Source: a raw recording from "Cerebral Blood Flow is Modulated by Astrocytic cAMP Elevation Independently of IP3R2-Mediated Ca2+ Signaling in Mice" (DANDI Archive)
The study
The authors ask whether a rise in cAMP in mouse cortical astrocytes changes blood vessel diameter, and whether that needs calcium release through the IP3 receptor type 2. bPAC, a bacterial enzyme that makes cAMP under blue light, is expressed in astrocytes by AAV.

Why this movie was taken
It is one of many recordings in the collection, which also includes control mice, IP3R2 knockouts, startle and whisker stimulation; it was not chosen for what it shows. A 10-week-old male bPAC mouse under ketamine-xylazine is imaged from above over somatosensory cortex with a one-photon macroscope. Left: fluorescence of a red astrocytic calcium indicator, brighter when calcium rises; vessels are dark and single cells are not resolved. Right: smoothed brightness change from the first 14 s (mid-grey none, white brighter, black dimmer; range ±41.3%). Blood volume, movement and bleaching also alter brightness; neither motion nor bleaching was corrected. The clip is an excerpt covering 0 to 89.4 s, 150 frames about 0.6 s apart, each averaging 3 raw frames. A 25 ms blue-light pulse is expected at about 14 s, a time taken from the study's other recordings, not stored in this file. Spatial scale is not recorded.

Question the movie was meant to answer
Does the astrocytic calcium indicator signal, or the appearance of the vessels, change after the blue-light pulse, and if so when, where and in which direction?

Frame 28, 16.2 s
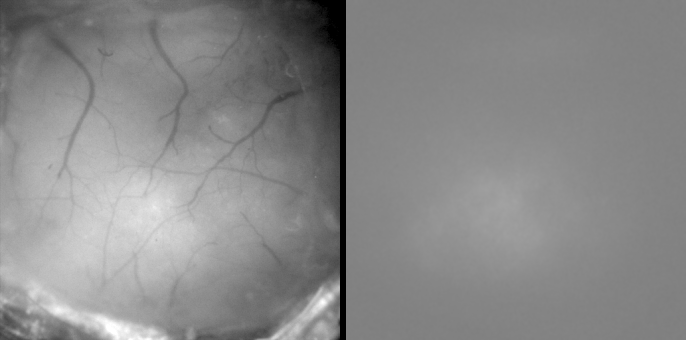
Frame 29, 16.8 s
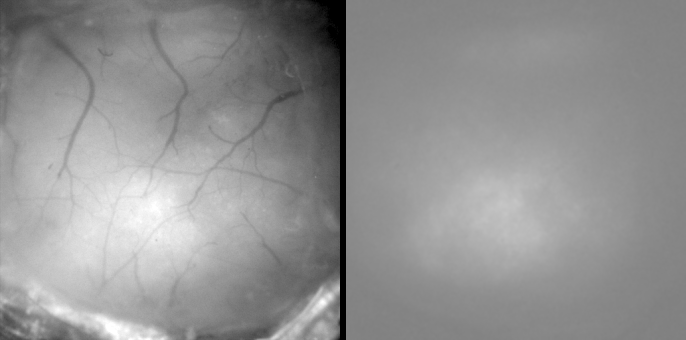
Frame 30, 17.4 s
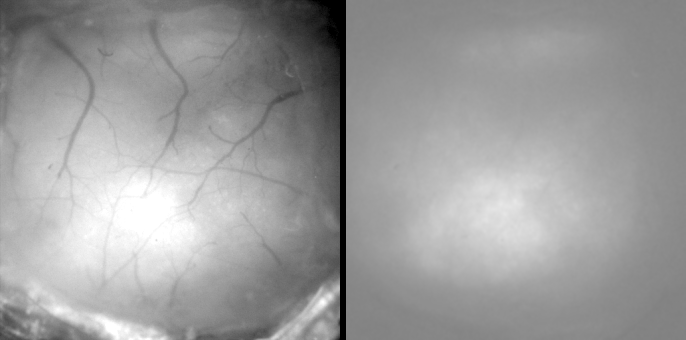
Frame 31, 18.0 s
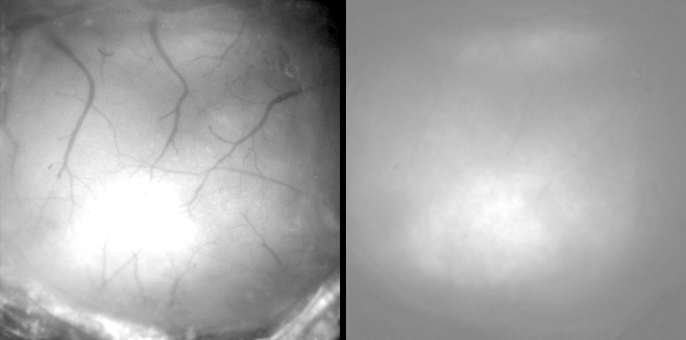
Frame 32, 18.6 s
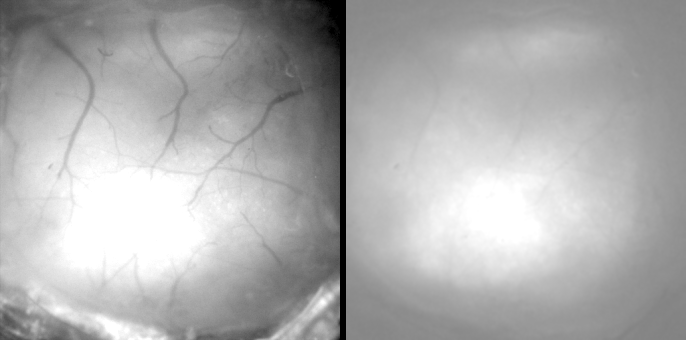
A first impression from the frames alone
The core stands out early, merges with its flanks in mid-decline, then stands out again: first to rise, nearly flat at 22.8-25.2 s, last to fall. Seen: the core is much brighter than its flanks at 16.2-20.4 s. At 22.8-25.2 s the change map is almost flat across the responding cortex. A patch with roughly the onset outline is distinct again at 27.6-33.0 s. A single response scaled by local strength and decaying in place would keep a constant core-to-flank ratio, so the notes' 'strengthens and declines in place' is incomplete. Inference: there may be two components, such as a brief, strong store release confined to the core plus a broader, slower elevation (calcium entry, or recruitment by a diffusible signal). Alternatively, an early dimming process in the flanks (added blood or a calcium undershoot) may expose the core's tail. Indicator saturation at the peak could also flatten contrast near the top, but would not easily give the flattest map at only a quarter to a third above baseline.

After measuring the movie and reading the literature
Bright centre leads its surroundings, fades unevenly
After a light pulse that makes cAMP in brain support cells, the calcium-indicator glow rose slightly earlier in the centre of the lit patch than beside it in all five recordings with the light-driven enzyme, but only in the two recordings of one mouse did the centre also return to baseline two to three seconds late, for a reason these movies cannot settle.

What cannot be settled comes first: with no blood-volume channel, dose map or unclipped peak, the cause is untested, and my first explanation of the late phase failed a longer test.

The reader noticed that a central patch is prominent early, nearly merges with its flanks around 23-25 s, then reappears. As a ratio this is right in 018: 2.6, then about 1.25 at 24 s, then 2.8 at 31 s, for every core and ring size tried and in both display panels. As an absolute difference it is not: the core's excess falls from 16% to 4-5%, holds until about 31 s, then fades without rebounding. The late patch overlaps the onset patch only partly.

The halves differ in generality. In 5 of 5 bPAC recordings the core rises first, by 0.2-0.5 s, and the ratio then falls. That lead is shorter than one averaged frame and rests on interpolation, but 016, which is unclipped, also shows it. The late recovery occurs in 2 of 5, both from one mouse, and in 0 of 3 under other subject ids. The control does not brighten.

A lag explains most of the early convergence, though onset ratios are overpredicted. Weaker light or cAMP away from the centre is my inference; amplitude and distance are confounded, and a travelling signal is not excluded. Static saturation fails, because the core differs at the same flank level on the way up and down.

For the late half I had proposed a lasting flank undershoot. It fits to 32 s but not to 60 s; a temporary offset of about 3% near 33 s is needed. The core reaches its dim plateau 2.4-3.0 s after the flanks in this mouse. Either the core keeps a slow calcium tail, or dimming starts earlier in the flanks, as the dark top and right suggest. The flanks do not dip below their plateau, and vessels do not grow darker after 30 s, so added blood has no direct support. I leave these about even. A general two-stage calcium programme is not required.

Could processing have made it? Frame averaging limits the lag's precision, smoothing does not create the U (left panel), clipping affects only the peak, and no motion was detected. Bleaching was not corrected and the excerpt starts and ends mid-recording; the control's central dimming shows that some later dimming occurs without bPAC.

The source paper was inaccessible. Nearest opened is PMC8019746, with light-strength-dependent latency and delayed neighbours in Gq astrocytes; PMC4468581 shows focus-first blood flow. What is left as new is modest.

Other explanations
1. Slow calcium tail in the core of this mouse: about 45% for the late half. For: core-flank difference holds at 4-5% from 24.6 to 30.6 s in both recordings; the flanks do not dip transiently below their plateau (018 minimum -4.97 vs plateau -4.75). Against: late patch displaced; absent in 3 of 3 other-id recordings.
2. Dimming that starts earlier in the flanks: about 45%. For: top and right of the field darken first and cross zero at 31.2-31.5 s vs tissue mean 32.8 s. Against added blood as the cause: vessels do not become darker relative to tissue after 30 s in 018 or 017 (contrast +0.1 to +0.3 points by 33-36 s, i.e. paler). This does not test capillary blood.
3. Reader's two calcium components (core release plus broad slow elevation): about 15% as a general programme. For: second and third SVD components 0.36% and 0.33% of variance, 13-14 times baseline energy. Against: lag and offset also produce extra components; no late recovery in 3 of 5. The broad component would have to be slow in the flanks, whereas the late excess is in the core.
4. Late undershoot alone: rejected for the early half. Full subtraction leaves 1.87 -> 1.26 -> 2.24.
5. Static indicator saturation: <5% as main cause. At flank 15.6% the core is 31.3% rising, 20.2% falling.
6. Travelling signal: about 15%. For: timing correlates with distance (r 0.60-0.80). Against: in 017 the remote top band rises no later than nearer cortex (17.18 vs 17.24 s); in 018 0.14 s later, in 026 0.14 s later, in 015 0.31 s later. Undecided.
7. Display clipping, smoothing or motion as the cause of the U: <3%.

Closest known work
Nearest: PMC8019746 (opened, passages): light-activated Gq receptor in mouse cortical astrocytes. Weak light gives calcium after 5.71±0.45 s, strong light a rapid rise; opsin-negative neighbours follow later, largely suppressed by a P2 blocker. Same: stronger drive is faster, neighbours are delayed. Differs: Gq not cAMP, single cells. Left as new: the sub-second core lead under a bPAC pulse in widefield (5 of 5), and the one-mouse late core excess.
PMC4468581 (opened, passages): ChR2 in astrocytes, laser speckle; blood flow rises at the focus first, later at 0.75 mm, 0.8-1.1 mm/s. Flow, not calcium; no scale here to compare speeds.
PMC10487464 (opened, passages): blue-LED Gq activation under a macroscope; vessel diameter, no astrocyte calcium maps.
PMC6981284 (opened, passages): astrocyte calcium and cAMP time courses to noradrenaline; no light-made cAMP.
PMC12119086 (not opened; abstract): haemodynamic occlusion contaminates widefield fluorescence.
PMC12554215 (not opened; abstract): red-light cyclase in cortical astrocytes; synapses, proteomics.

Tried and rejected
Constant ratio after ramped or full undershoot subtraction: not restored. Scaled single trace: rejected in 5 of 5. Lag plus permanent undershoot: fitted the short window but failed to 60 s; withdrawn. Vessel contrast as a sign of added blood: not supportive after 30 s. Static saturation: rejected by hysteresis. Distance versus amplitude regression: collinear, unstable. Remote-band test for a front: undecided. Recovering the clipped peak: impossible, left panel also saturates in the core. Transient fits in 026, 016 and 015: bring little after 27 s or land at the bounds or near the peak, so not interpreted.

